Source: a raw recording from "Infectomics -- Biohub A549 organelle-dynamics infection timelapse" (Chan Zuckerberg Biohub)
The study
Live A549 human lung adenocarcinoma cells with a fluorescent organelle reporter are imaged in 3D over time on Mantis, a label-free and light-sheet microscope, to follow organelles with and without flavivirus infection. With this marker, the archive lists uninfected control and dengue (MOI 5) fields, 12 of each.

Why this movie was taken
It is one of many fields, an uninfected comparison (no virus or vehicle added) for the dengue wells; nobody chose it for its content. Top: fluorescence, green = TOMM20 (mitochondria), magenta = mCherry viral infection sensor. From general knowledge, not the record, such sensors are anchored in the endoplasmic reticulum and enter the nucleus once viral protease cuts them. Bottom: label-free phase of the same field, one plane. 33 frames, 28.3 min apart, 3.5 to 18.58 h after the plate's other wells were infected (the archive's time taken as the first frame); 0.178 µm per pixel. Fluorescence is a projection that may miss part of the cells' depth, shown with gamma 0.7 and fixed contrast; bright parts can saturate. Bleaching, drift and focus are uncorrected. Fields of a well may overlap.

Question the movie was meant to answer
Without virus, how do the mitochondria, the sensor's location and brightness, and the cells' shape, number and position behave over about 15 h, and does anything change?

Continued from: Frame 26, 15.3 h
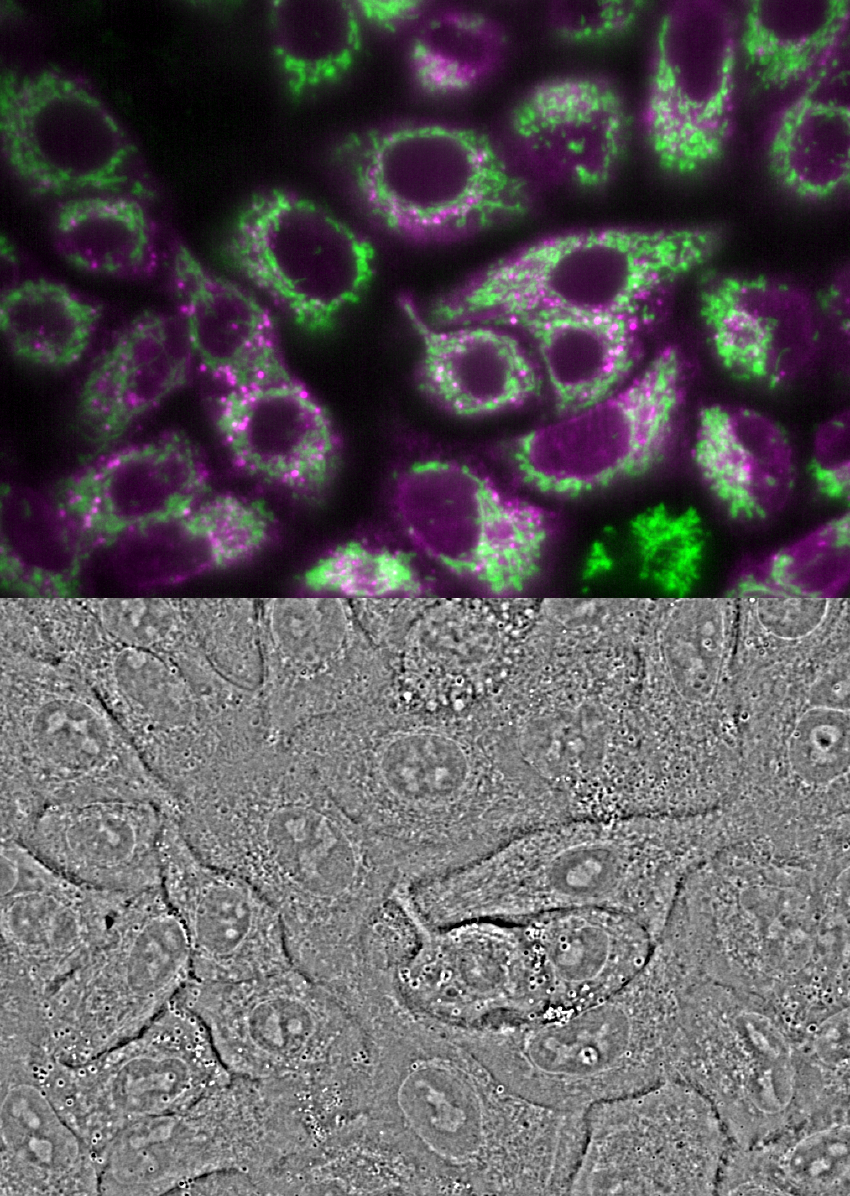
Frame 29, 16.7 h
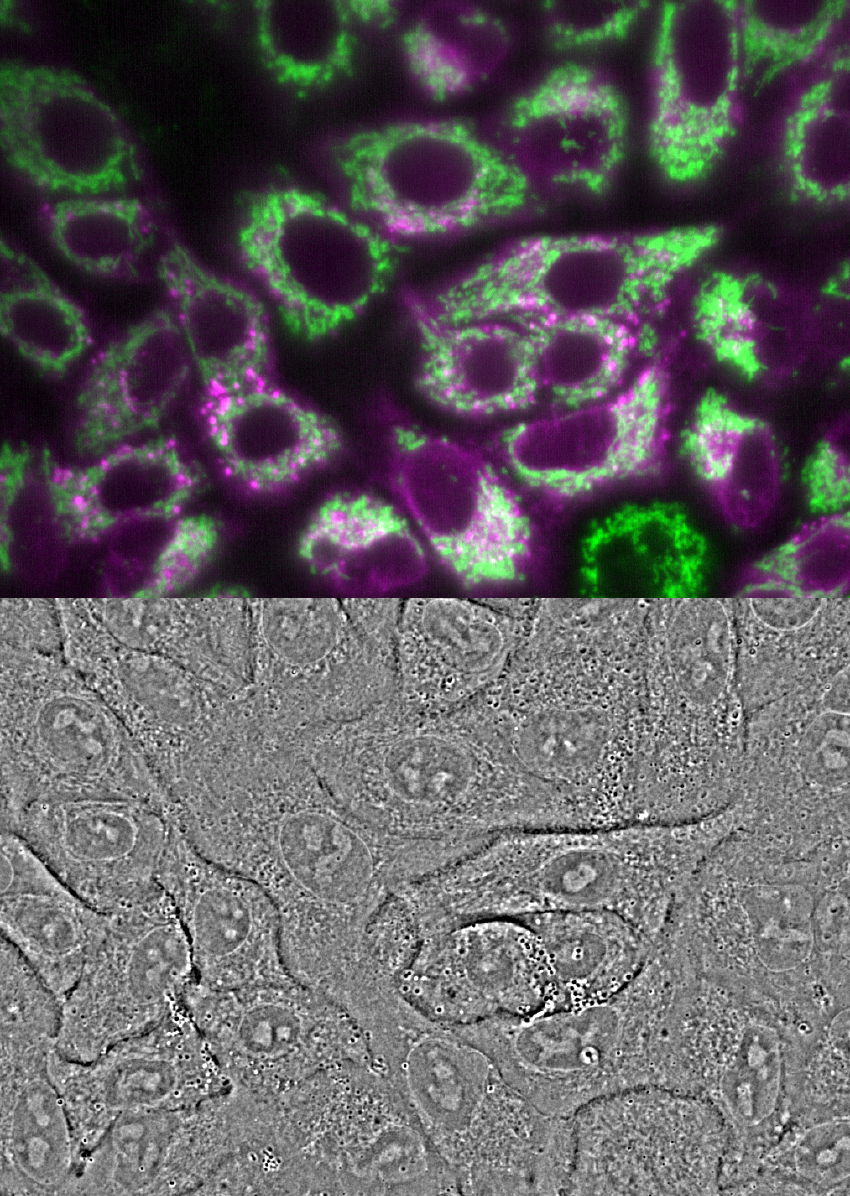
No new division is visible over this interval: the sheet instead spreads and rearranges its organelles. The central granule-rich cell gives up most of its thread. By 15.8 h the thread is short, and at 16.2 to 16.7 h its base is a small sensor-bearing wedge with mitochondria only at its root. This still fits a tether being drawn in, though a brief re-spreading at the corner is possible. Meanwhile the elongated cell above pushes its mitochondria-rich end along the same line, over the top of the granule-rich pair, with a dark seam between the two. Because membranes are unlabelled, the outer haze at this corner cannot be assigned to either cell.

The vesiculated upper-edge cell still carries refractile bodies at 16.2 h, but by 16.7 h phase shows a flat cell with nucleoli and few of them. It was therefore probably not dying; the bodies may have been surface blebs that retracted, though a single phase plane could have lost them. Sensor haze persists over its nuclear area.

The sensor-negative cell at lower right opens its mitochondrial clump into a ring around a dark centre. Interphase sensor patterns hold, without clear new nuclear accumulation.

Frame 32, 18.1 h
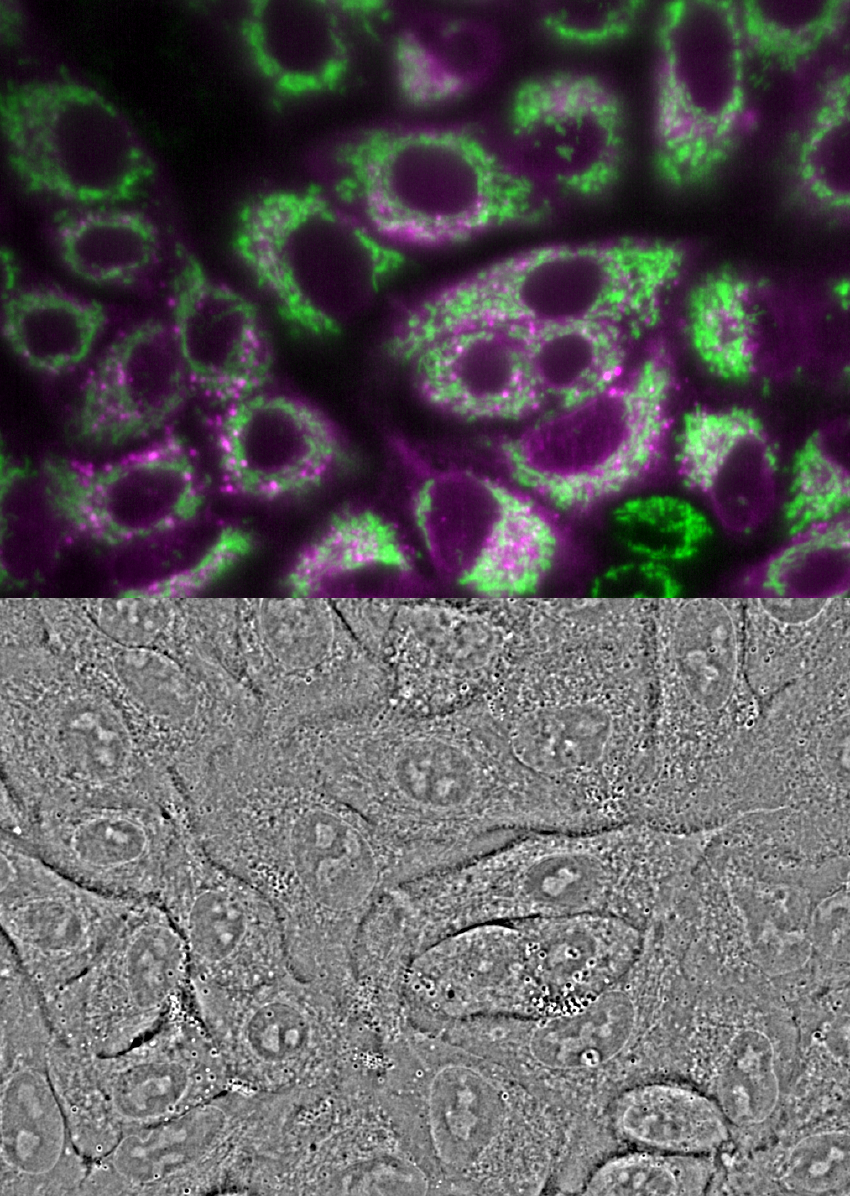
The sensor-negative cell at the lower right divides. It rounds fully by 17.2 h, is two bodies by 17.6 h and is starting to flatten at 18.1 h, with a faint nuclear outline in the upper daughter. The mitochondrial ring at 16.7 h, half an hour before rounding, was probably already mitotic entry. Short mitochondria encircle the dividing cell and pass to both daughters, as expected when mitotic kinases drive DRP1-dependent fission [PMC8595210]. Neither daughter shows a sensor peak, which suggests that the postmitotic gathering elsewhere is mCherry signal rather than autofluorescence or TOMM20 bleed-through.

The corner where the central granule-rich cell held its thread is now smooth: the phase edge of the pair closes over it, and mitochondria of the cell above fill the space just outside. The thread has probably been absorbed and its place taken by the spreading neighbour.

Left of the central cluster, an interphase cell opens its mitochondrial ring into a one-sided pack within an hour, again showing that this arrangement is reversible.

The upper-edge cell is crowded with refractile bodies again at 18.1 h, so its recovery was not lasting; recurrent blebbing or a focus change could explain this. Low central nuclear haze stays streaked, without a clear rise.

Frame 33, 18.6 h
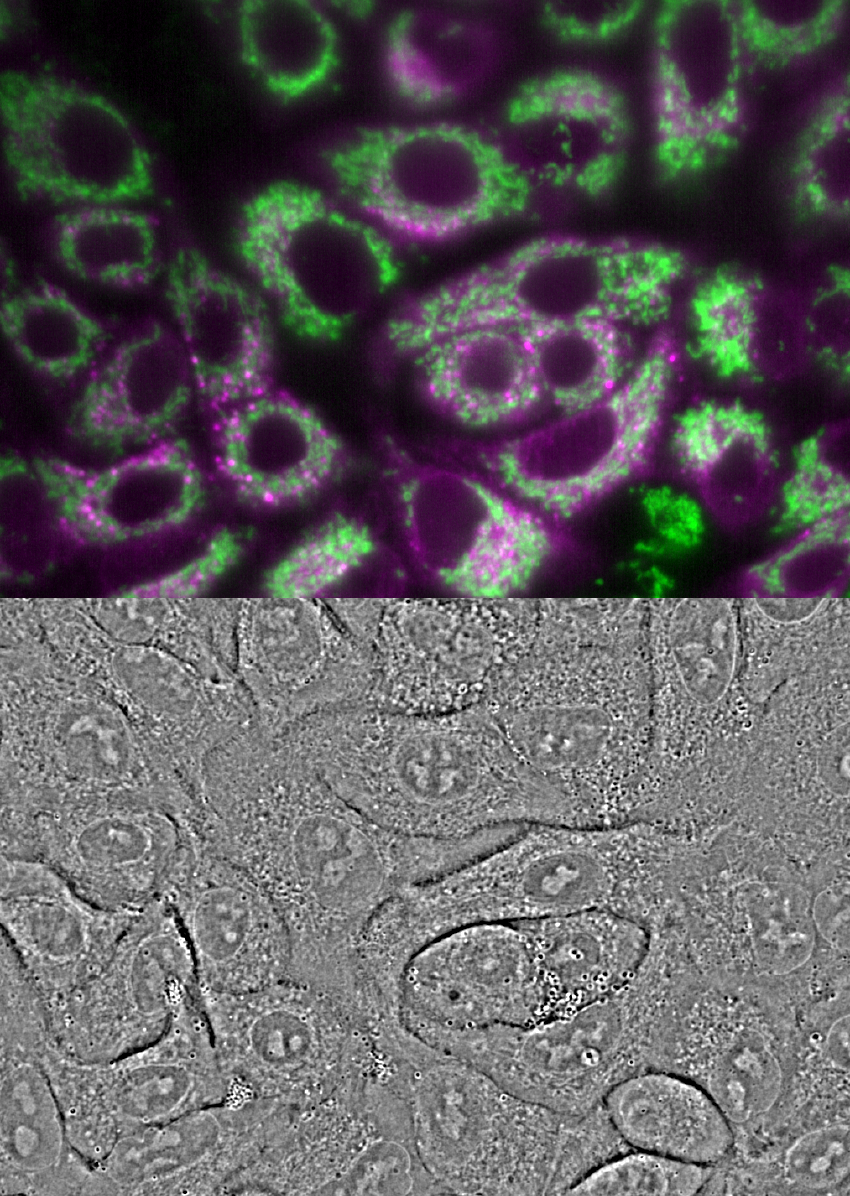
The sensor-negative daughter still fully in view keeps reorganising after division. Its mitochondria collapse within one frame from a ring into a compact clump on one side of the re-formed nucleus, which phase outlines at the other end of the thick-edged cell, with a few strands trailing toward its sister. The daughter thus goes straight from the mitotic ring to the one-sided pack seen in interphase neighbours, probably as microtubules refocus on its centrosome. The sensor clusters of other daughters gather in the same place, beside the nucleus.

In the low central cell with the large one-sided pack, the strand beside the nucleus thins and becomes beaded, while small mitochondria appear in its sensor-bearing process. Transport along microtubules, with local fission, is likely, and ER-rich cytoplasm seems to lead. Left of the central cluster, a cell wraps mitochondria back around its nucleus. The upper-edge cell keeps its refractile bodies but shows nucleoli, so it remains unresolved.

Over 15 h, then, these uninfected cells divide, spread and rearrange mitochondria without a sustained, field-wide shift of sensor into nuclei. Sensor clusters beside nuclei and patchy, steady haze over them are the baseline.

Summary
These uninfected A549 cells form a living, proliferating sheet. TOMM20-marked mitochondria keep repositioning, probably along microtubules, as the cells crawl, spread and divide. The sensor stays mainly in perinuclear haze and puncta, as expected for an ER-anchored protein without viral protease. The main cell-free gaps close, from roughly 900 µm² at 3.5 h to under 100 µm² by 12.5 h.

Six divisions are visible: on the left (5.9–6.3 h), at the right edge (6.8–7.3 h), at lower right (10.1–10.6 h), on the left again (10.1–11.0 h), in an apparently multinucleate cell near the right edge (13.9–14.3 h), and in the sensor-negative cell (17.2–17.6 h). Two more are probable where rounded cells meet the field edge, at the top (11.0–11.5 h) and lower left (11.5 h). Rounding and cleavage take roughly an hour, and both daughters inherit mitochondria. Between divisions, mitochondria shift reversibly between rings, one-sided packs and strands, without general fragmentation. The central granule-rich cell extends a thread (12.9–15.3 h) and loses it by 17.2 h, as its upper neighbour spreads over that place. No death is evident, although the vesiculated upper-edge cell remains unresolved.

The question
The movie answers this largely. Without virus, cells divide, move and fill space, while mitochondria rearrange but remain a perinuclear network (compare 3.5, 12.5 and 18.6 h). The sensor shows no nuclear entry. Its brightest gatherings (6.3, 7.7 and 14.3 h) lie beside re-forming nuclei. The patchy interphase haze is present from 3.5 h and does not rise: in the two hazy low central cells it stays level or falls. A dengue field of the same experiment differs plainly, with most nuclei solidly filled by 14.3 h and brighter still at 18.6 h; mock-infected cells carrying a similar sensor likewise showed no nuclear increase [PMC9640912]. Steady filling of a nucleus, rather than one bright spot near it, is therefore the sign to trust.

Whole-field sensor signal does not fall (it ends slightly higher as cells fill the field), although some nuclear areas dim. Cell number is uncertain because cells cross the field edge. One field without a nuclear marker cannot set a false-positive rate.

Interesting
1. *A multinucleate or lobed cell divides (12.5–15.3 h).* Two nuclear profiles, and a third at the field edge, lose nucleoli by 13.4 h and their sensor rims together by 13.9 h. The daughter in view re-forms a two-lobed nucleus or two touching nuclei. Cancer cells with two nuclei often enter mitosis, and clustered centrosomes can give them a bipolar division [PMC3208627]. I am confident of the division and unsure about nuclear number, ploidy and the sister. Live DNA and centrosome labels would test this.

2. *Sensor gathers beside the nuclei of many new daughters, but not all.* The right-edge parent had such a cluster before dividing, and its daughter keeps one for hours. Lysosomes, other vesicles or ER collected at the centrosome would fit; early endosomes are known to cluster at spindle poles [PMC6163544]. Uninfected cells lacking the sensor, in another well, are nearly dark in this channel, which argues against bleed-through. Lysosome, Golgi and centrosome markers in 3D, plus an uncleavable sensor, would separate these.

3. *Two granule-rich central cells become a tightly nestled pair.* They are apposed at 8.7 h and share a smooth outline by 17.2–18.6 h, with granules concentrated near their contact while the cell above spreads along that outline. This could be adhesion, crowding or early enclosure by neighbours, with granules consumed or moved. Apposition is certain; enclosure and granule loss are tentative in one phase plane. Membrane, E-cadherin and lipid-droplet labels in 3D would test this.

